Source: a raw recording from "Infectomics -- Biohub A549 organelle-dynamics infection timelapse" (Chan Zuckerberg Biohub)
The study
Live A549 human lung adenocarcinoma cells carrying fluorescent reporters were filmed on Mantis, a combined label-free and light-sheet fluorescence microscope, under three conditions: uninfected (well B2, no virus or vehicle), dengue virus at MOI 5 (B3) and Zika virus at MOI 5 (B4). The collection pairs label-free and fluorescence images of cells over time; 81 fields were filmed per condition.

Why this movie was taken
It is one of the Zika fields (well B4), not chosen for what it shows, and may be uneventful. Left panel: fluorescence, green = CAAX-mScarlet (plasma membrane), magenta = H2B-IFP (nucleus). Right panel: label-free phase of the same field, one plane. No channel reports which cells are infected. 11 frames, 120 min apart, from 5 to 25 h after infection (taking the archive's 'hours post perturbation' as the first frame); 0.260 µm per pixel. Fluorescence is a projection that may not span the cells' whole depth, shown at fixed contrast with gamma 0.7; the brightest parts can saturate. Bleaching, drift and focus are uncorrected. Virus was added before the first frame. Fields of one well can overlap, so they are not independent replicates.

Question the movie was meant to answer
What, if anything, changes in the shape, number, membrane and nuclei of cells in a Zika-exposed well between 5 and 25 h, and does it differ from uninfected and dengue wells?

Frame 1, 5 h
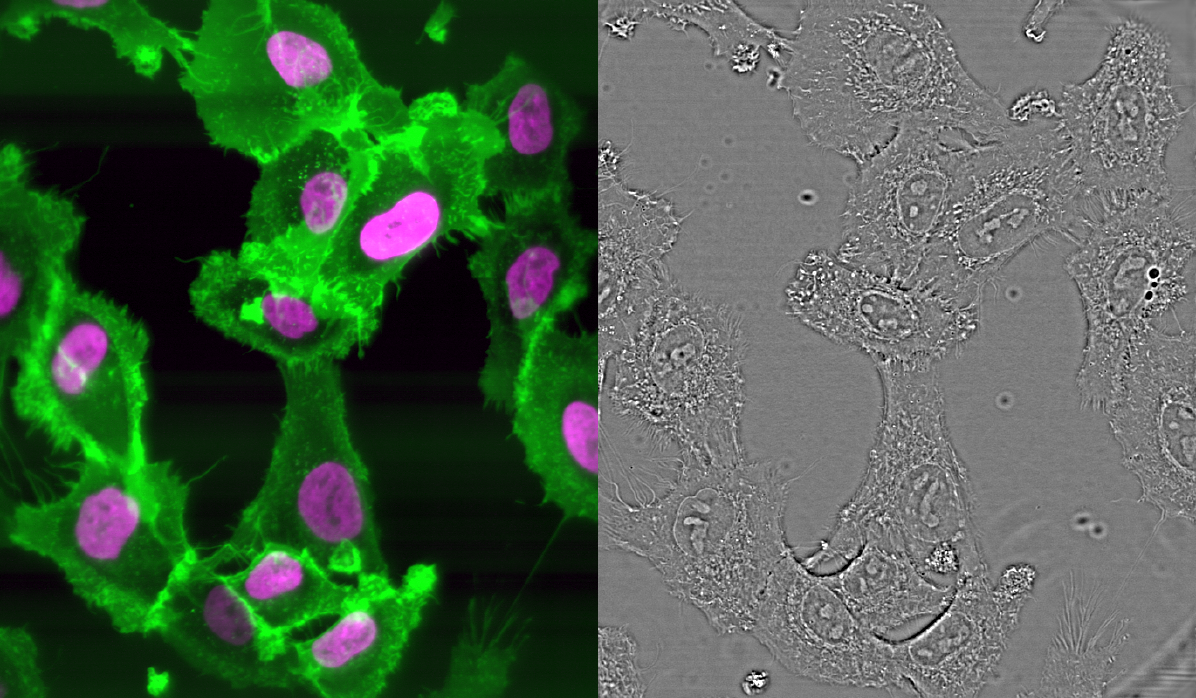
These A549 cells are lung adenocarcinoma epithelial cells that spread on the substrate, migrate, divide and form loose contacts. Lipid-anchored CAAX-mScarlet outlines their plasma membrane and some internal membrane, while H2B-IFP marks chromatin. In other work, Zika virus enters by endocytosis, fuses in acidified endosomes, and translates and copies its RNA on remodelled ER. The experiment asks whether that hidden takeover eventually alters cell shape, division or survival. Nothing here identifies infected cells, and at 5 h any replication is probably too early to deform them.

The population now looks healthy and subconfluent. Cells form chains around open substrate, well spread and fringed with fine protrusions and retraction fibres, so adhesion and actin-driven edge activity are intact. The membrane reporter is strongest where neighbours overlap or fold their surfaces. One central cell has a compact CAAX-rich patch beside its nucleus, perhaps endosomal or Golgi membrane, or a surface fold. The nuclei are smooth ovals with clear nucleoli in phase; none shows mitotic condensation or apoptotic fragmentation. One nucleus has far more H2B signal, most likely from uneven reporter expression, though DNA content could contribute. A cell in the right-hand chain holds a few round, refractile inclusions near its nucleus, possibly lipid droplets or vacuoles; alone, they are not evidence of infection.

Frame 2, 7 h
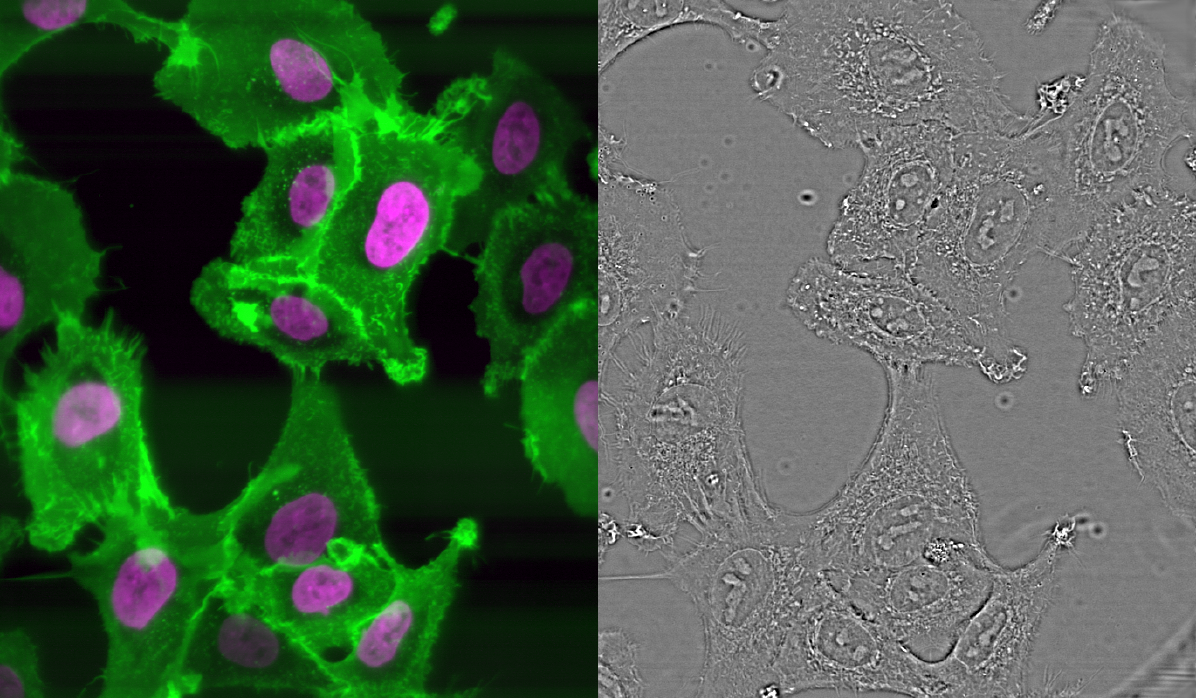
The cells are rearranging by ordinary migration and contact-making, with no visible sign of viral damage. The lower-left cell has advanced toward the cell that bridges the central gap, and their bodies now meet along a shared border. The smooth concave edge they form around the open substrate suggests contractile actin pulling between anchored ends. The bridging cell still holds its upper neighbour, but by a narrower tip drawn into a few fine strands, so that contact is probably under tension. The left-hand cell has shifted toward the lower cluster, leaving a fringe of fibres at its upper edge, as expected when a cell retracts and adhesions lag behind.

The CAAX-rich patch beside the central nucleus persists for two hours, favouring an internal membrane compartment over a passing surface fold. The refractile inclusions in the right-hand cell are no longer evident; they may have dispersed or left the phase plane. Nuclei remain intact, with no mitosis or apoptosis. Uninfected A549 cells could move this way too.

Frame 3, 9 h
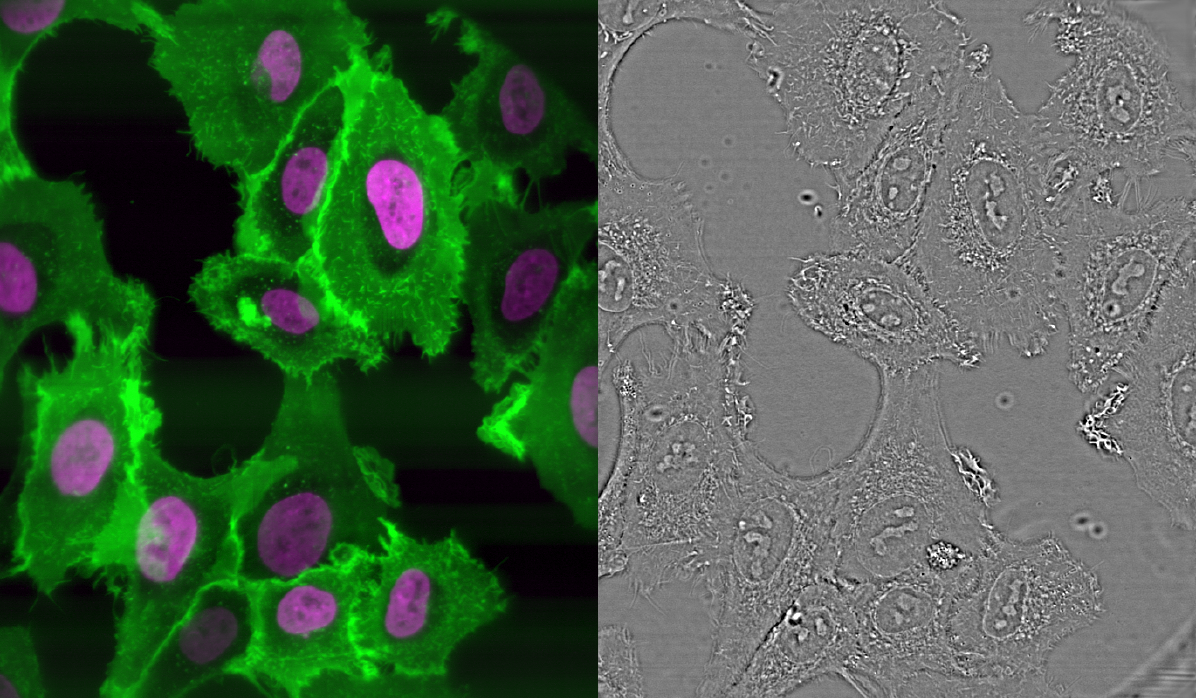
The cells are still remodelling their edges vigorously, so membrane trafficking and actin assembly look well supported. The lower-right cell has replaced its thin, bright-tipped extension with a broad, fringed front over open substrate, a switch from retracting tail to spreading lamella. Folded ruffles, CAAX-rich and high-contrast in phase, have appeared on the bridging cell's free flank and on the right-hand cell facing the gap. They probably mark protrusions that lifted and folded back after poor adhesion. The cell with the strongest H2B signal has also spread into a wide lower margin.

The bridging cell still holds its upper neighbour, and its narrowed tip has widened again from about 10 to 14 µm, so tension at that contact has probably eased or the tip has respread. Its nucleus now has a larger outline, consistent with flattening as it spreads. The left-hand cell has moved farther down against its neighbour. The perinuclear CAAX patch persists, reshaped against the nucleus, further favouring an internal compartment. No mitosis, death or infection-specific change is visible.

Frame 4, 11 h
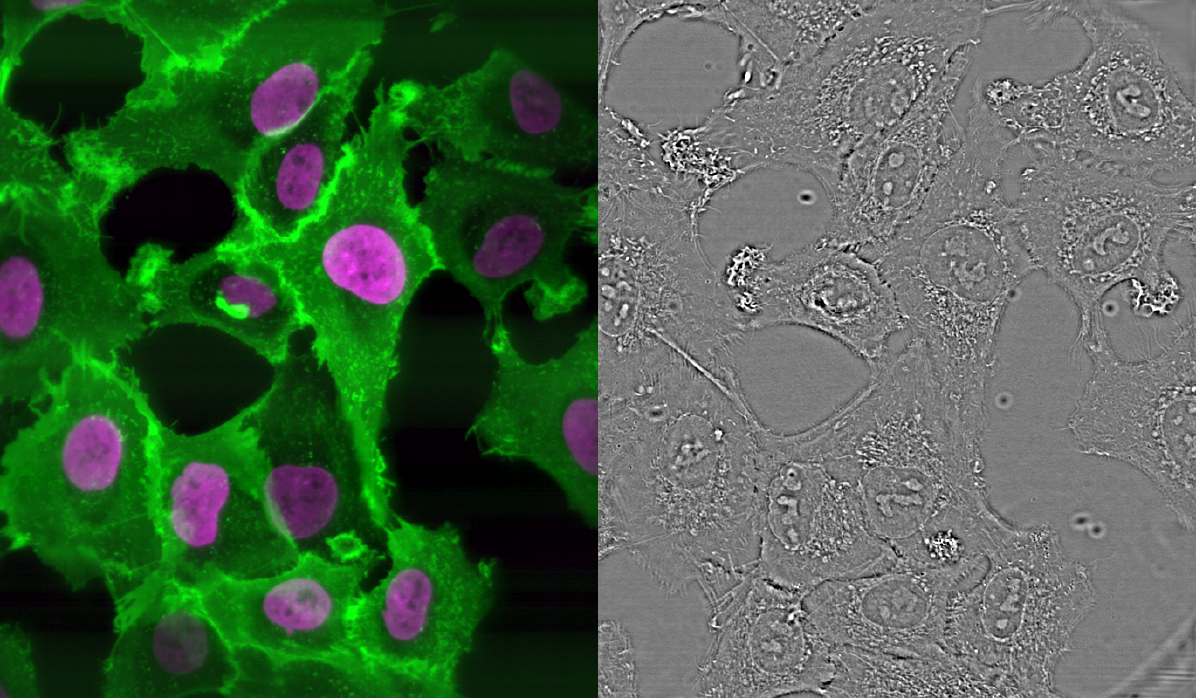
The cells are closing the gaps between them by spreading and making new contacts, so polarity, adhesion and actin-driven protrusion still work. The cell with the strongest H2B signal has sent a long, tapered process along the bridging cell's flank to the lower cluster. Its elongated nucleus has become rounder and about a quarter larger in outline, probably flattening as cytoskeletal forces on it shifted. The upper cell has spread toward its left-hand neighbours while the central cell has reached the left-hand cell, dividing the open substrate into rounded holes. Their smooth rims suggest edges under contractile tension. A folded ruffle marks the central cell's advancing end.

That cell's CAAX patch now hugs and seems to indent its nucleus. Zika replication membranes can deform nuclei in other work, but this patch was already present at 5 h, making that explanation weak here. The bridging cell's nucleus has one flattened side but has shrunk only slightly, so the cell remains flatter than at 5–7 h. No mitosis or death is evident.

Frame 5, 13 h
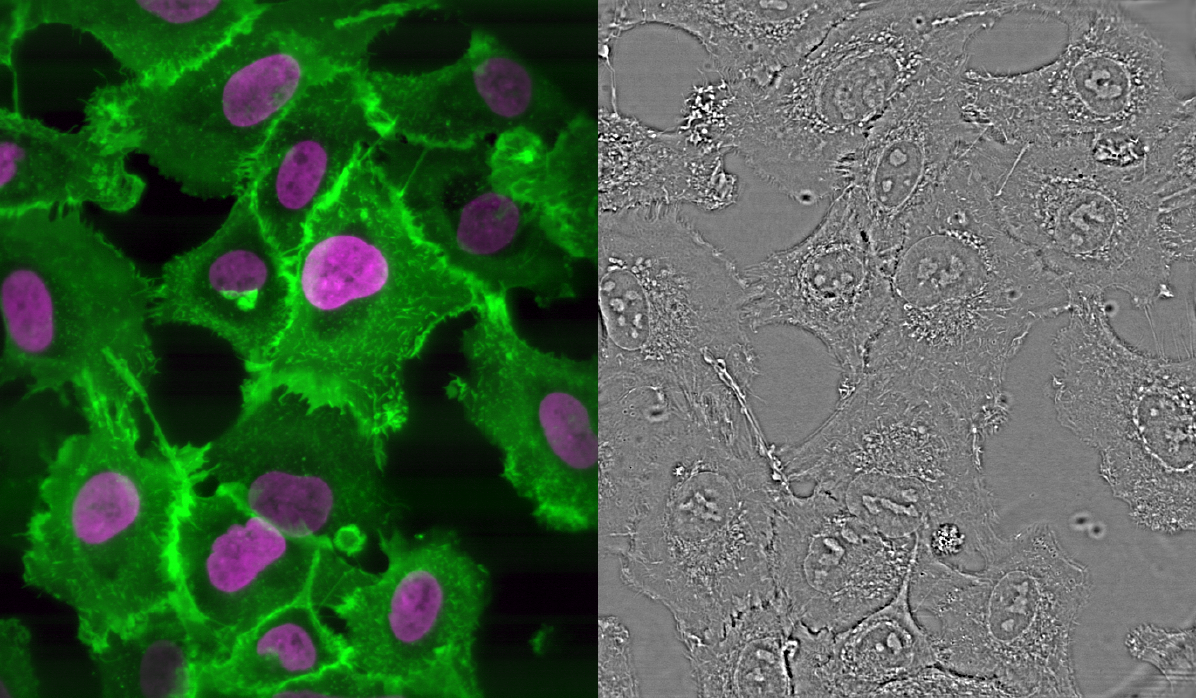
The cells are exchanging old contacts for new ones, which shows that adhesions can still be released and actin still drives spreading. The cell with the strongest H2B signal has withdrawn its long process from the lower cluster and now ends in a broad, ragged margin overlapping the bridging cell. Curled, CAAX-rich membrane and trailing fibres at its corner fit recent retraction, with excess surface not yet resorbed. On its other side it has met the right-hand cell, which spread toward it. Its nucleus stays broad and essentially smooth, so this retraction has not bent it appreciably.

The central cell has replaced its advancing ruffle with a polygonal, finely fringed outline. Its CAAX patch persists, and the otherwise rounded nucleus is flattened exactly where the patch abuts it, strengthening the idea that this compartment presses on the nucleus. A cell with a ruffled front has also moved in at upper left.

No nucleus shows mitosis or fragmentation, and this remodelling needs no viral explanation.

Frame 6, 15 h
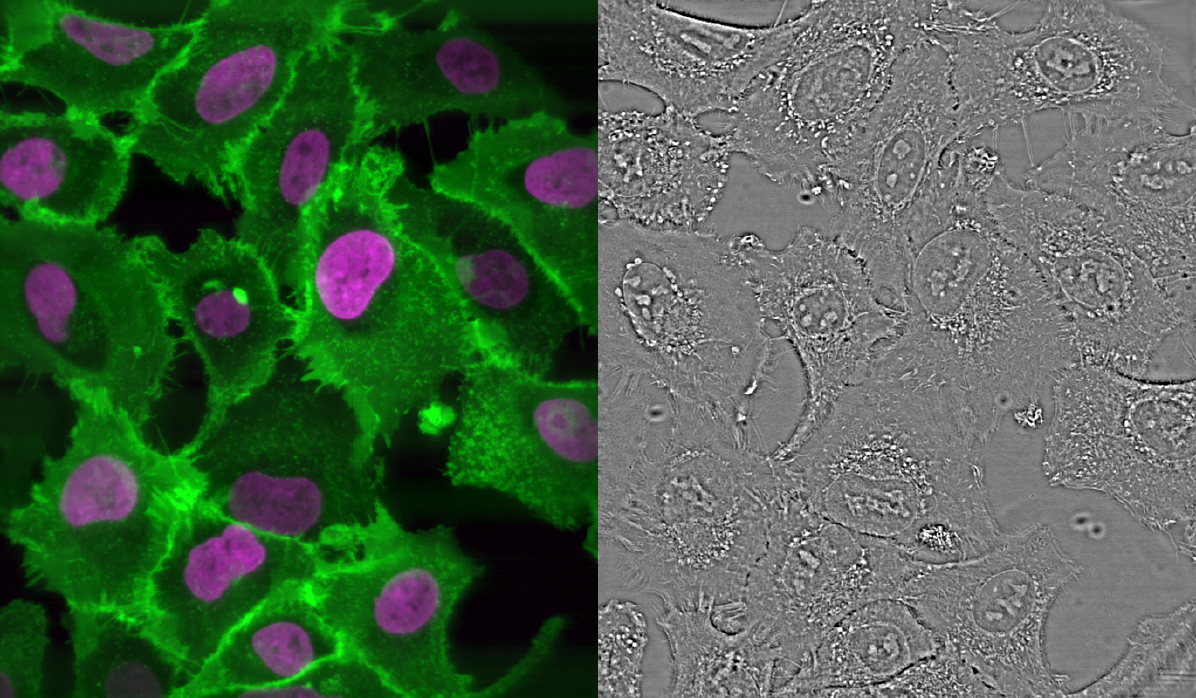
The cells continue to trade contacts and reshape, with adhesion and cytoskeletal forces still working. The central cell has rounded its upper body and drawn out a narrow process to the lower cluster, while the cell with the strongest H2B signal has shifted its ragged margin off part of the bridging cell and spread toward the right.

The central cell's CAAX patch has moved to the opposite side of its nucleus and become more compact. The flattening where it sat has gone, which supports reversible pressing by a mobile compartment; nuclear rotation or centrosome repositioning could carry it there. The bridging cell's nucleus has broadened and gained a shallow dent, and its lower neighbour's is more deeply notched. Neither change is specific to Zika.

The right-hand cell has pulled back its lower front and carries dense surface speckles, probably microvilli or small folds storing excess membrane. Beside it lies an isolated CAAX-rich clump, perhaps membrane shed during retraction. No mitosis or nuclear fragmentation is visible.

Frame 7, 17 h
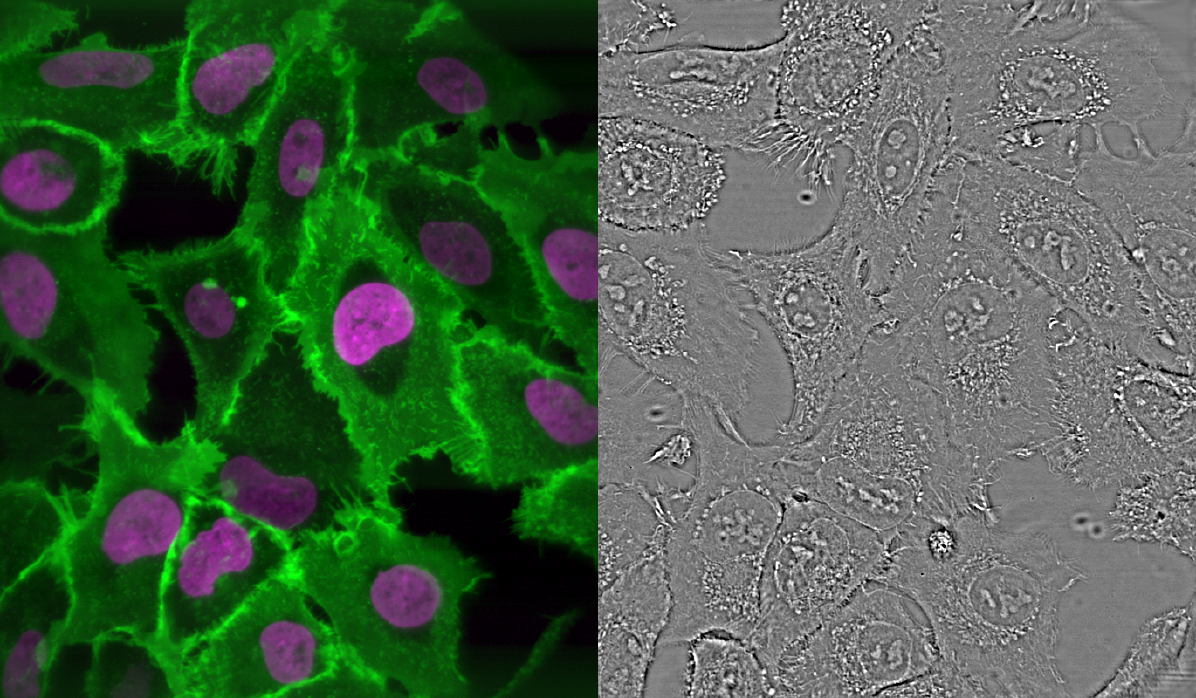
The cells are still tightening contacts and spreading, so motility remains intact, but several nuclei are more distorted. The clearest is the left-hand cell ringed by bright membrane: its nucleus, nearly smooth at 15 h, now has a notch about 3 µm deep filled with faint CAAX signal, as if an internal compartment were pushing in. The cell with the strongest H2B signal has lengthened its border with the right-hand cell, and its nucleus has gained a shallow notch about 1 µm deep. It faces a CAAX-poor, granule-rich zone, probably where organelles or the centrosome crowd the nucleus. Zika replication compartments form beside the nucleus and can enclose the centrosome in other work (PMC13517270), but ordinary cytoskeletal load would suffice. The bridging cell's nucleus is also more bent, and its lower neighbour's more lobed.

The central cell's CAAX patch has separated into a nuclear cap and a round spot nearby, as a dynamic endosomal or Golgi compartment might. Fainter patches overlie the upper and bridging cells' nuclei, though the latter lies away from the main dent.

The right-hand cell, if tracked correctly, has spread and lost most surface speckles, consistent with spending stored membrane. The shed-looking clump beside it is gone. No mitosis or nuclear fragmentation is visible.

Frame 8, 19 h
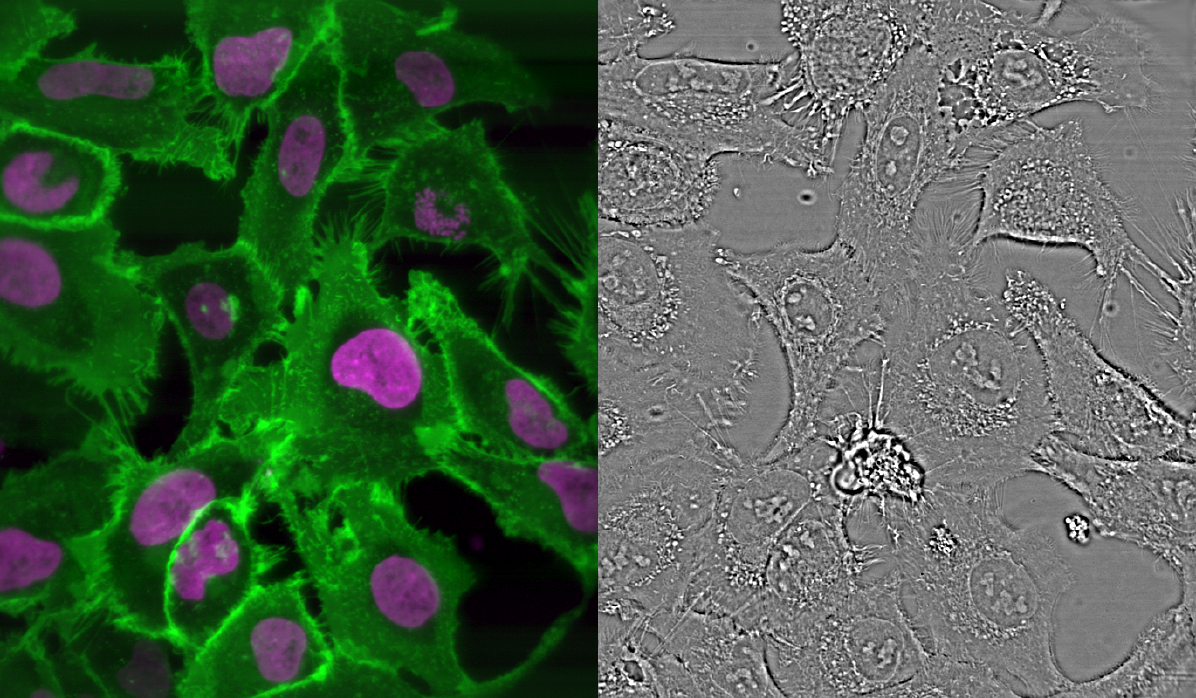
Several fates now break the steady migration: one cell appears to be dying, one is probably entering mitosis and another has filled with vacuole-like bodies. The bridging cell, flat at 17 h, has collapsed into a shrunken, blebbed, highly refractile body trailing retraction fibres, and its nucleus is no longer visible in H2B. Apoptosis or another lytic death is likely, though the rounded cell may sit above the imaged depth. The cell with the strongest H2B signal has spread toward the vacated space.

The top-right cell has developed a coarse cluster of sharp-edged, vacuole-like pockets beside its intact nucleus, where only fine granules lay at 17 h. Zika causes cytoplasmic vacuolation in other cell types (PMC7508361), but endosomal or stress swelling could look alike, and neither this nor one unmarked death can be attributed to virus.

The cell below it has resolved its chromatin into coarse clumps around a hollow and lost distinct nucleoli in phase. As it draws in, it leaves long retraction fibres, fitting late prophase or prometaphase.

The left-hand cell ringed by bright membrane has a C-shaped nucleus, its notch now nearly 7 µm deep. The lobed lower nucleus has a CAAX patch over its notch. The central cell's CAAX patch persists, as a cap and a spot over its nucleus. A small refractile fragment with a faint H2B spot beside the right-hand gap may be apoptotic debris.

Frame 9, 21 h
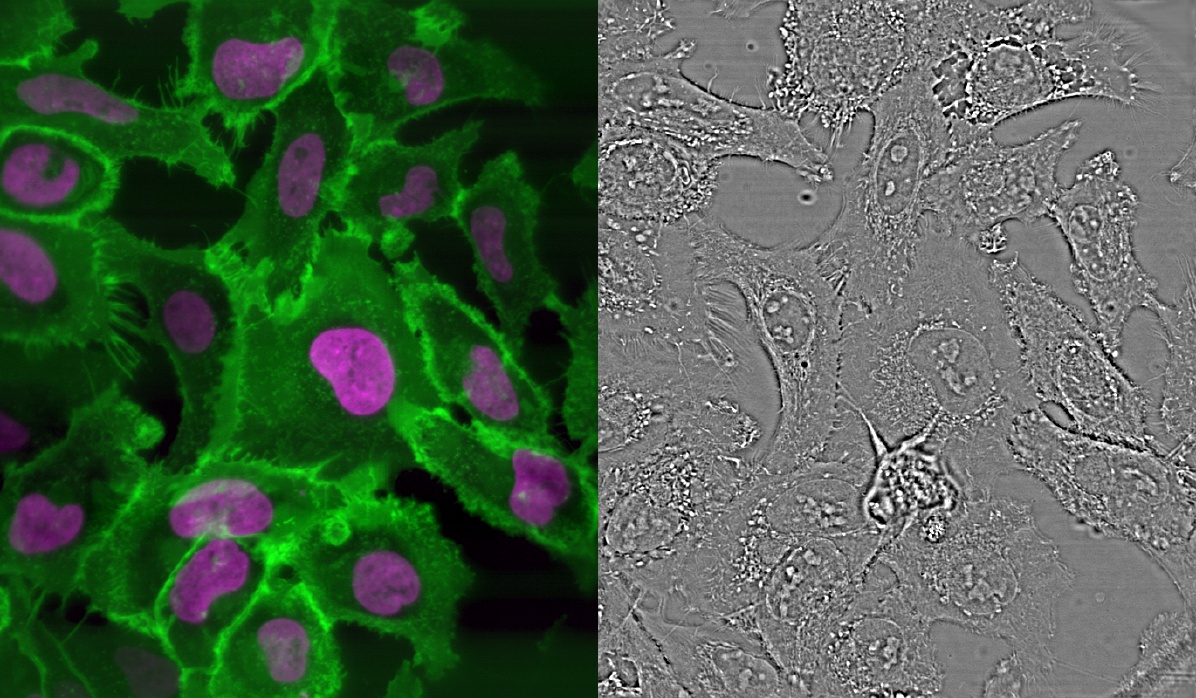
The suspected mitosis has most likely finished. Where one cell held clumped chromatin at 19 h, two small neighbouring cells now carry separate nuclei, one curved and one elongated. Each covers about 60% of the mother nucleus's 17 h area, and both are as faint in H2B as she was, unlike the brighter cells at the right. They are probably daughters that have respread and are re-forming their nuclei. Division fell between frames, so a migrant cannot be fully excluded, but cycling evidently continues in this Zika-exposed well.

The collapsed cell remains refractile and irregular, held by thick fibres, with no H2B nucleus matching it. Two hours without respreading strengthens the case for death, though it may still lie above the fluorescence depth. The cell with the strongest H2B signal has spread broadly beside it.

The top-right cell keeps its vacuole-like pockets, now on both sides of the nucleus, yet stays attached and spread. The lobed nucleus has partly smoothed, so that deformation is at least partly reversible. The C-shaped nucleus has not relaxed: its arms curl farther around a core of faint CAAX signal, as though wrapping an internal compartment. The nucleus above the lobed one is slightly notched, with CAAX-rich membrane at the dent. The central cell's long-lived patch is gone from its nucleus, perhaps dispersed or out of depth. None of this identifies infection.

